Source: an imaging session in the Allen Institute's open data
# The VIP cells of a running mouse swell most with one picture in eight

VIP interneurons in visual cortex are best known for following locomotion. In this patch of primary visual cortex they had every reason to stay active, because the mouse ran almost without pause and covered 1.6 km in 75 minutes. Yet for long stretches the cells were nearly quiet. Then, every minute or two, they swelled together for about ten seconds.

The swells look like spontaneous changes of brain state, but many of the largest had a visual cause. They came when one particular photograph, out of eight familiar ones, was being flashed. Of 39 cells, 34 were most active with that picture. They hardly reacted to its first flash, took several seconds to build up, and were still briefly pushed down each time it appeared. The likeliest reading is that running supplies a steady drive, that pictures hold the cells back, and that one picture holds them back least.

## The circuit and the experiment

VIP cells are inhibitory neurons named for the vasoactive intestinal peptide they make. Their main targets are somatostatin (SST) interneurons, which inhibit the dendrites of pyramidal cells. Active VIP cells therefore tend to free pyramidal cells from inhibition. SST cells inhibit VIP cells in return, so the two populations compete.

Other work shows that locomotion activates VIP cells, even in darkness (Pakan et al., 2016, eLife). Weak, low-contrast stimuli can excite them, whereas high contrast suppresses them and favours SST cells (Millman et al., 2020, eLife). In mice performing the task used here, novel pictures excite VIP cells. Familiar pictures suppress them, and their activity ramps up between flashes (Garrett et al., 2020, eLife).

This session comes from one five-month-old female mouse in the Allen Institute's Visual Behavior project. Her VIP cells expressed the calcium indicator GCaMP6f. They were imaged 175 µm deep, in layer 2/3, across a field of about 350 by 400 µm. Some of the dimmer ones may be branches or out-of-focus cell bodies. She had been trained to report picture changes and had seen these pictures in 22 earlier sessions. On this day she only watched, and no rewards were given.

For an hour, a picture appeared for a quarter of a second every three quarters of a second, with grey in between. Each picture repeated for a series of typically 12 flashes before another took over. There were 353 such changes, and 165 flashes were left out at random. Five minutes of grey screen came before and after, and ten showings of a 30-second film ended the session.

Activity is given as ΔF/F, the percentage by which fluorescence exceeds a cell's quiet level, averaged over cells unless stated. Differences are in percentage points. The pictures are numbered here from most to least effective. A trace of screen light reached the microscope and confirmed the timing of the flashes to within one imaging frame, 32 ms. Activity for each picture was measured in the grey gaps, which are free of that artefact.

## 1. Nearly all the cells favour the same picture

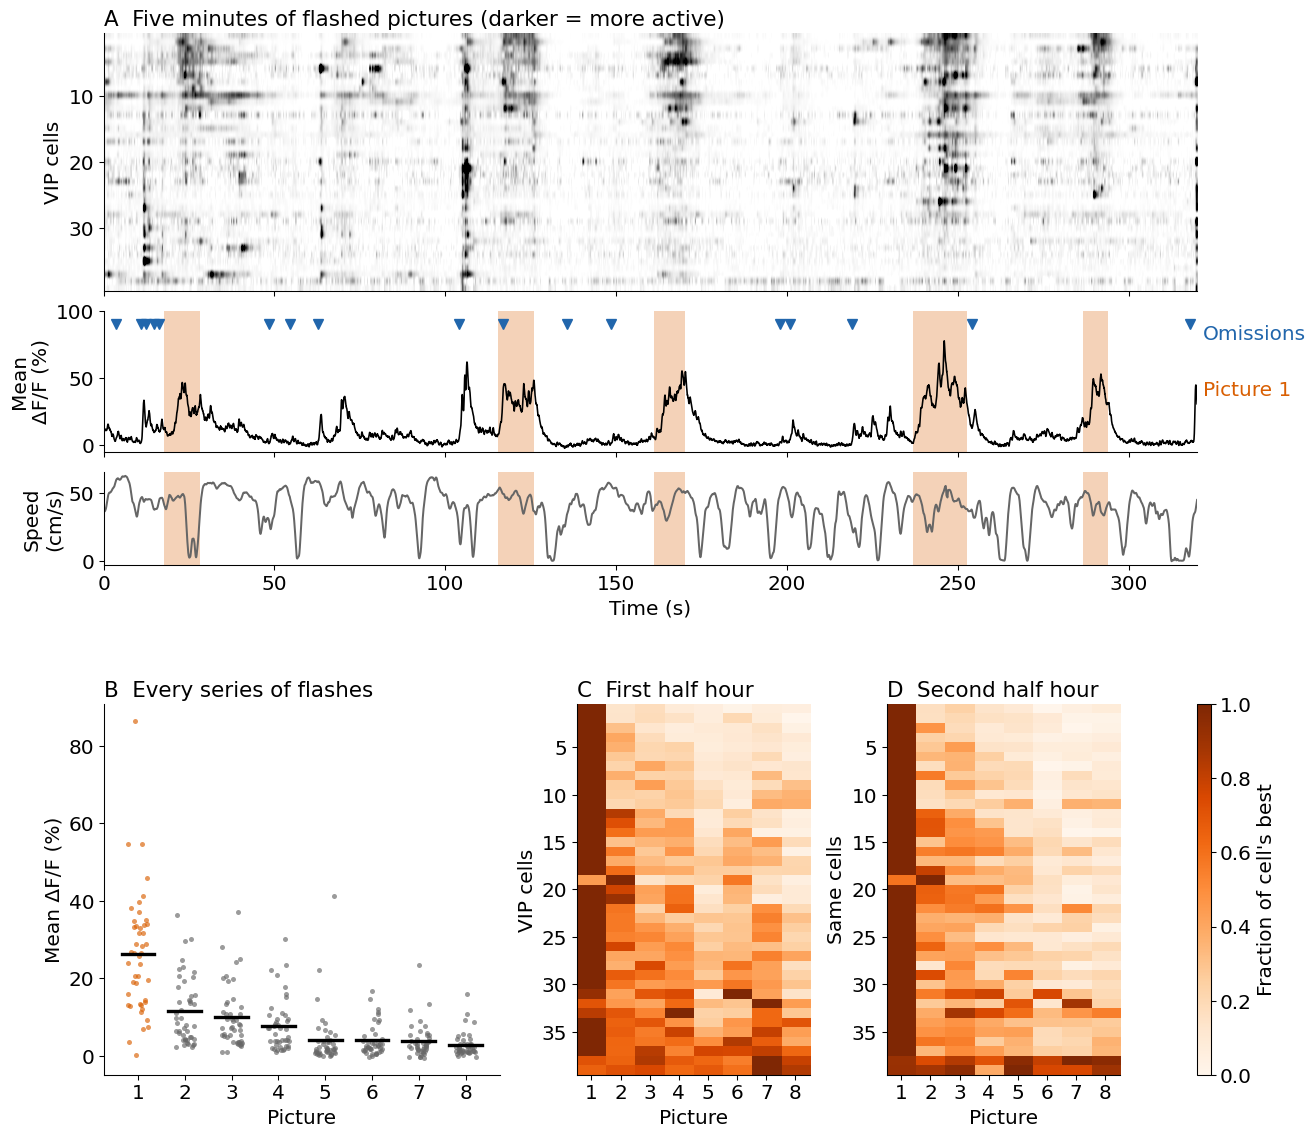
Panel A shows the swells arriving with picture 1 while the mouse runs on. Once a series was under way, the population averaged 26% ΔF/F with picture 1. Pictures 2, 3 and 4 gave 12%, 10% and 8%, and the remaining four gave 3 to 4% (panel B, one dot per series). One exceptionally active cell enlarges these averages, and without it picture 1 gave 16% against 2 to 8%. But the median cell was also 3.3 times as active with picture 1 as with the rest.

Picture identity significantly affected 37 of the 39 cells, and the cells largely agreed on the ranking. The median correlation between two cells' eight-picture profiles was 0.87. Because the cells fluctuate together, about 20 would share a favourite by chance, so it matters that the preference was also stable. Picture 1 was best for 33 cells in the first half hour and 36 in the second, and 35 cells kept the same favourite (panels C and D). A cell's profile in one half correlated with its profile in the other at a median of 0.92, or 0.65 among the seven lesser pictures alone.

Behaviour differed only slightly between pictures. With picture 1 the mouse ran about 3 cm/s faster and her pupil was nearly 1% wider, but both also rose with picture 8, the least effective. At matched speeds of 30 to 45 cm/s, activity was 31% with picture 1 and 7% with the others. Nor was the agreement merely a shared glow from surrounding fibres. With that background subtracted in full, 33 cells still preferred picture 1.

These cells thus report one common quantity far more than eight separate identities. A plausible mechanism is that they all pool the activity of the same neighbourhood, which views one part of the screen. Picture 1 may have little contrast in that part and so recruit little SST inhibition. This is a guess, since the pictures were not available for inspection and receptive fields were not mapped. It predicts that VIP cells viewing another part of the screen would agree on a different picture.

## 2. The preference builds up with repetition

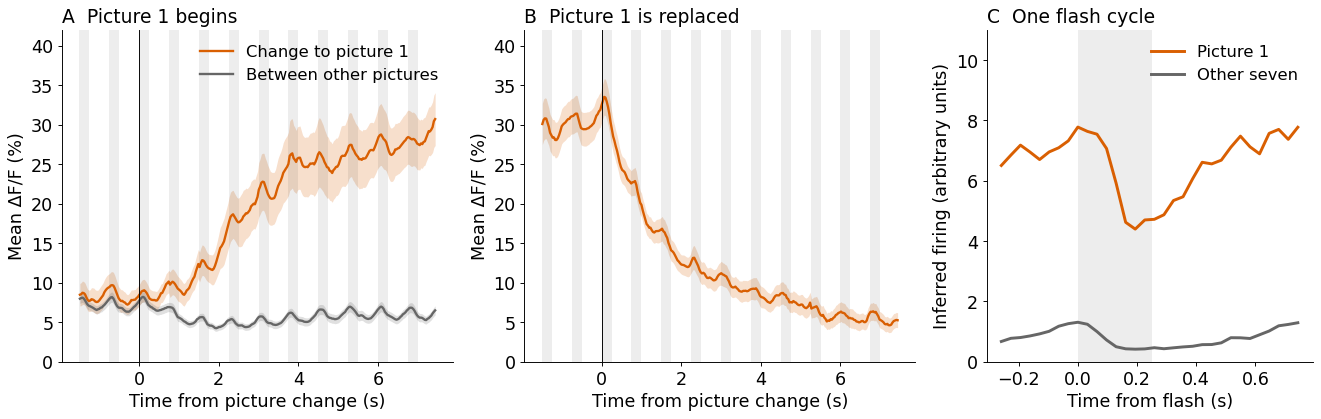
Visual responses are often largest when a stimulus is new. These cells did the opposite (panel A; grey bars mark flashes, and bands show standard errors). Activity stood at 7.7% before picture 1 arrived and at only 8.6% after its first flash. It reached 14% after the third flash, 19% after the fourth and 25% after the sixth. The rise was half complete at 2.5 s (95% interval 2.1 to 3.4 s).

The fall was faster. When another picture took over, half the excess was gone in 1.3 s (1.1 to 1.5 s; panel B). Simple accumulation of calcium signal would make the rise and fall mirror each other. Firing inferred from the fluorescence showed the same asymmetry, needing about three flashes to get halfway up and one to get halfway down.

Even the favoured picture interrupted the cells. Their inferred firing fell by about 40% within 0.2 s of each flash and recovered in the grey gap (panel C). The other pictures cut firing by about 70%, from a much lower level. Much of that contrast comes from the most active cell, which supplied two thirds of the inferred firing with picture 1. Among the remaining cells, picture 1 cut firing by about 60%. So the preference for picture 1 appears mainly as a raised level that carries over from flash to flash.

A weaker version of this time course followed other changes. When one lesser picture replaced another, activity dipped from 6.9% to 4.8% over the second and third flashes, then crept back. The mouse also tended to brake at a change, perhaps a habit from the rewarded task. But her braking faded from 6 cm/s in the first quarter hour to nothing in the last, while the neural dip was present in both (2.3 and 3.4 points, with about 1 point in between). The dip was as large when she did not brake.

The probable mechanism is that a fresh picture recruits strong inhibition, which then adapts. During sustained gratings, SST responses mostly decline over seconds while VIP responses grow (Heintz et al., 2022, Nature Communications). Models show that mutual inhibition between the two types can amplify a small imbalance, or even act as a switch (Hertäg and Sprekeler, 2019, PLoS Computational Biology). Picture 1 may be the only one weak enough for VIP cells to gain the upper hand reliably as that adaptation proceeds.

## 3. The response to a missing flash depends on what came before

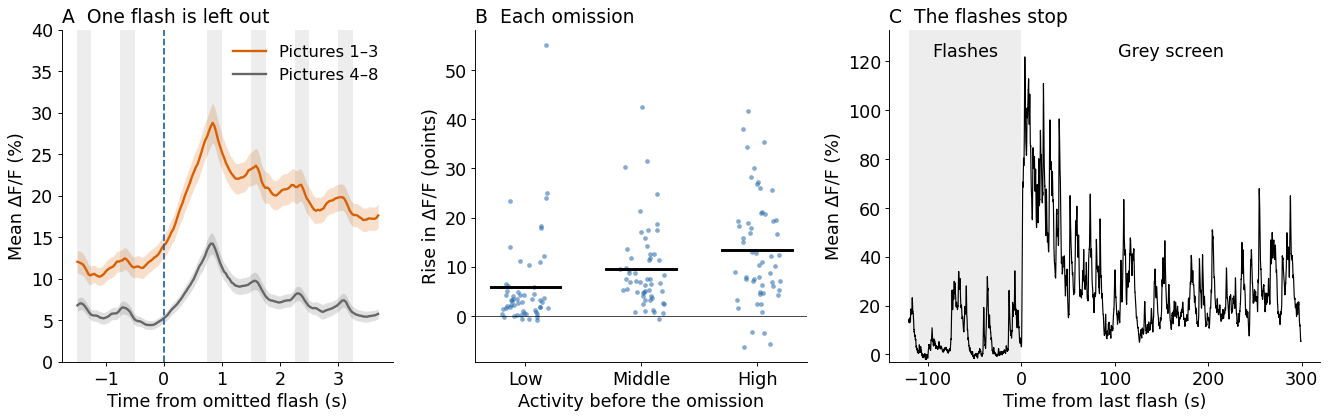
The familiar omission response was present without any task or reward. When a flash was left out, 37 of 39 cells became significantly more active, by 9.6 points on average. About 30 still did with the background glow fully subtracted. The ordinary flash cycle moved the population by only 1.6 points. Activity was already climbing when the flash was due, and it kept climbing until about 0.1 s after the next real flash began. About a quarter of the excess remained 3 s after the omission. The cells that responded most in the first half hour also did so in the second (rank correlation 0.91).

Every omission shows the same grey screen, yet the responses were very unequal. The largest fifth of omissions supplied 54% of the total rise. The rise averaged 12.6 points within series of pictures 1 to 3 and 7.6 points within the others (panel A; p = 0.001). The ranking did not match exactly. Picture 5 allowed a rise of only 3.5 points, less than the otherwise quieter picture 8.

The cells also rose further when they were already active (panel B). After low, middle and high preceding activity, the rise was 5.9, 9.5 and 13.3 points. This relation held when the picture was taken into account (rank correlation 0.33). The indicator may exaggerate both effects, since it brightens more per spike in an already active cell. It made little difference whether the mouse slowed or sped up during the omission (10.1 against 9.2 points).

The response looks less like a fixed alarm signal than like continued recovery from suppression, starting from wherever the circuit happens to stand. That agrees with electrical recordings in this task, in which visual cortical firing ramps through the time of the omission without a break (Nitzan and Buzsáki, 2025, Science Advances). An expectation signal remains possible, because the flash rhythm was never varied.

## 4. When the flashes end, the population surges

The end of the hour was in effect an omission that never finished (panel C above). Activity climbed to 122% within 4 s, a peak matched only once in the hour, during picture 1. It averaged 73% over the first 30 s, against 7% in the 30 s before. No half minute in the whole preceding hour had exceeded 38%. Nearly every cell took part, with 37 rising above the 99th percentile of their own earlier half-minute averages. Running increased modestly, from 24 to 32 cm/s, and pupil diameter changed by less than 1%. The surge happened only once, and it began more steeply than almost any omission response, so the circuit may have been unusually excitable at that moment.

After the first minute, the population settled at about 24%, close to the level reached with picture 1. The opening grey screen also kept activity high. The population averaged 18% then, and fell to 6% over the first five minutes of pictures. This supports the view that picture 1 mostly lets the cells approach what they would do with no picture at all. It may also excite some of them, since the most active cell reached twice its grey-screen level with picture 1.

The two grey periods were not equal, however. The median cell averaged about 4% in the first and 13% in the settled part of the second, and 33 cells were more active the second time. Activity during the pictures had also crept up, from 2% to 6% in the median cell between the first and last ten minutes. An hour of stimulation may have left the inhibitory pathway fatigued or the VIP cells more excitable. But the mouse also ran faster in the closing grey period, with a pupil a quarter wider, and slow optical drift could contribute.

## 5. Running raises activity, but faster running adds nothing

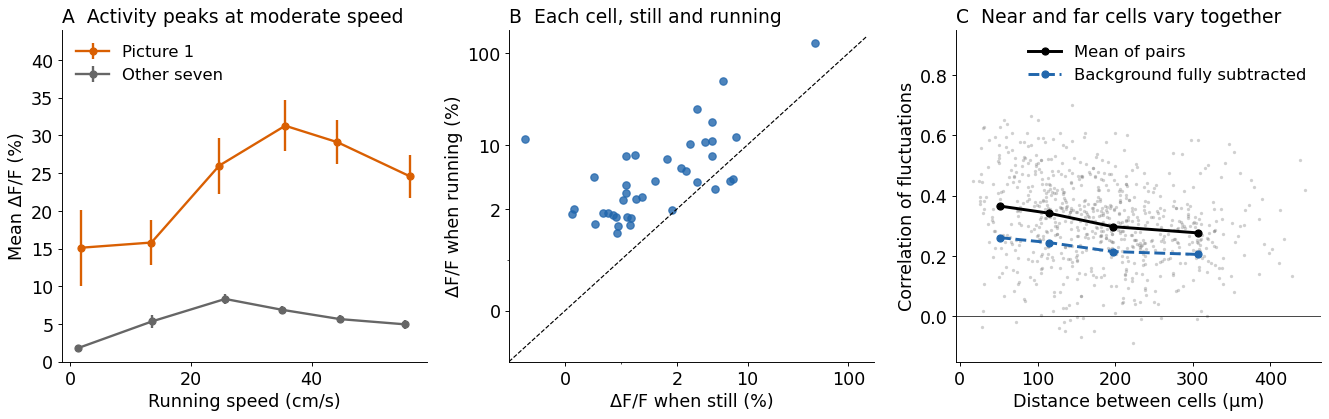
The mouse was moving for 95% of the picture hour, at a median of 36 cm/s. Her rare still moments were mostly brief and fell mainly in the last 20 minutes. In them the population averaged 3.4%, against 9.7% when she ran faster than 20 cm/s. Thirty-six cells were more active during running (panel B). Allowing for the stimulus, the increase was significant in 16 cells.

The effect levelled off at about 25 to 35 cm/s and then declined slightly (panel A). Above 20 cm/s, the median cell's correlation with speed was −0.03. Ten cells became significantly less active at higher speeds, and only one became more active. Pupil size added little, with a median correlation of 0.03.

As a result, speed and pupil together predicted none of the flash-to-flash variation in population activity in held-out stretches of the session. The recent sequence of pictures predicted 35% of it, although only 9% for the median single cell.

During her one long rest, about 20 s, the population lay flat at its quiet level, and two omissions raised it by less than half a point. That episode is only suggestive, since weak pictures were showing and her eye could not be tracked.

The locomotor drive to VIP cells is generally attributed in part to acetylcholine. It may have sat near its ceiling for most of this session, which would explain why the visual control stands out so clearly. In a mouse that alternated between rest and running, the same cells might look mainly like movement detectors.

## 6. A slow fluctuation is shared across the whole field

Picture 1 did not always have the same effect. The middle 80% of its 45 series ranged from 10% to 41% ΔF/F. Such variation was shared between cells. With the average effects of pictures and omissions removed, 98% of cell pairs were positively correlated, with a mean of 0.31. The common fluctuation had a time scale of about 8 s, with a weaker tail lasting tens of seconds.

Distance mattered little (panel C above). Cells less than 75 µm apart correlated at 0.37, and cells more than 250 µm apart at 0.28. With the background glow fully subtracted, these values fell to 0.26 and 0.21, and the dependence on distance became marginal (p = 0.055). Similarity of picture preference was nearly as flat, at 0.77 for near pairs and 0.70 for far ones. Whatever coordinates these cells reaches across at least several hundred micrometres.

The slowest part of the fluctuation had an unexpected companion. It tracked shifts of about a micrometre in the position of the brain. The correlation had a magnitude of 0.34 with no delay and a broad peak of 0.42 when activity lagged by about 27 s. A change of focus should brighten some cells and dim others. Here 35 cells moved in the same direction, and their inferred firing followed too. My guess is that the shifts mark changes in posture or effort that come with a change in neuromodulation. An optical contribution cannot be excluded.

## 7. A few cells follow other rules

One cell ran in the opposite phase to its neighbours. It was excited by the flashes, rising 1.5 points for a repeated picture and 3.5 points for a changed one, and it showed no omission ramp. Another consistently preferred picture 2 in both halves of the hour.

A third cell had neither a clear picture preference nor an omission response, and might have passed for unresponsive. During the first showing of the film it reached 460% ΔF/F, four times its largest peak in the picture hour. Its average then fell from 82% on that showing to 31% on the second and 7% on the third, with partial returns later. On every showing it was most active in the film's first ten seconds. The population, at 29% just before the film, averaged 34%, 14% and 4% over the first three showings, while running speed stayed above 50 cm/s on average. It then recovered to between 11% and 15% on showings five to nine.

The early fading could be adaptation after five minutes of grey, or a passing change of state, since the first showing coincided with the mouse setting off after a brief stop. The film was probably not new to her, as she had been through this kind of session before. The exceptional cells may belong to different VIP subtypes, or may receive stronger direct visual excitation that outweighs the common suppression. Their molecular identity is unknown.

## What this suggests about the circuit

In this one mouse, layer 2/3 VIP cells shared a slow signal that accounted for about 40% of their flash-to-flash variation. Running raised it, flashes of familiar pictures pushed it down, and its level carried the history of the last few seconds. The build-up with picture 1, the omission ramp and the final surge could all be one process, a release from visual suppression, seen over different lengths of time.

If so, the circuit would lift inhibition from pyramidal dendrites when a moving animal has had weak local input for a few seconds, and restore it in about a second when strong input returns. That would be a useful way to adjust sensitivity to the scene. It remains a hypothesis, because neither SST nor pyramidal cells were recorded. Its most direct prediction is that SST cells in this same patch respond least to picture 1 and fade as it repeats.

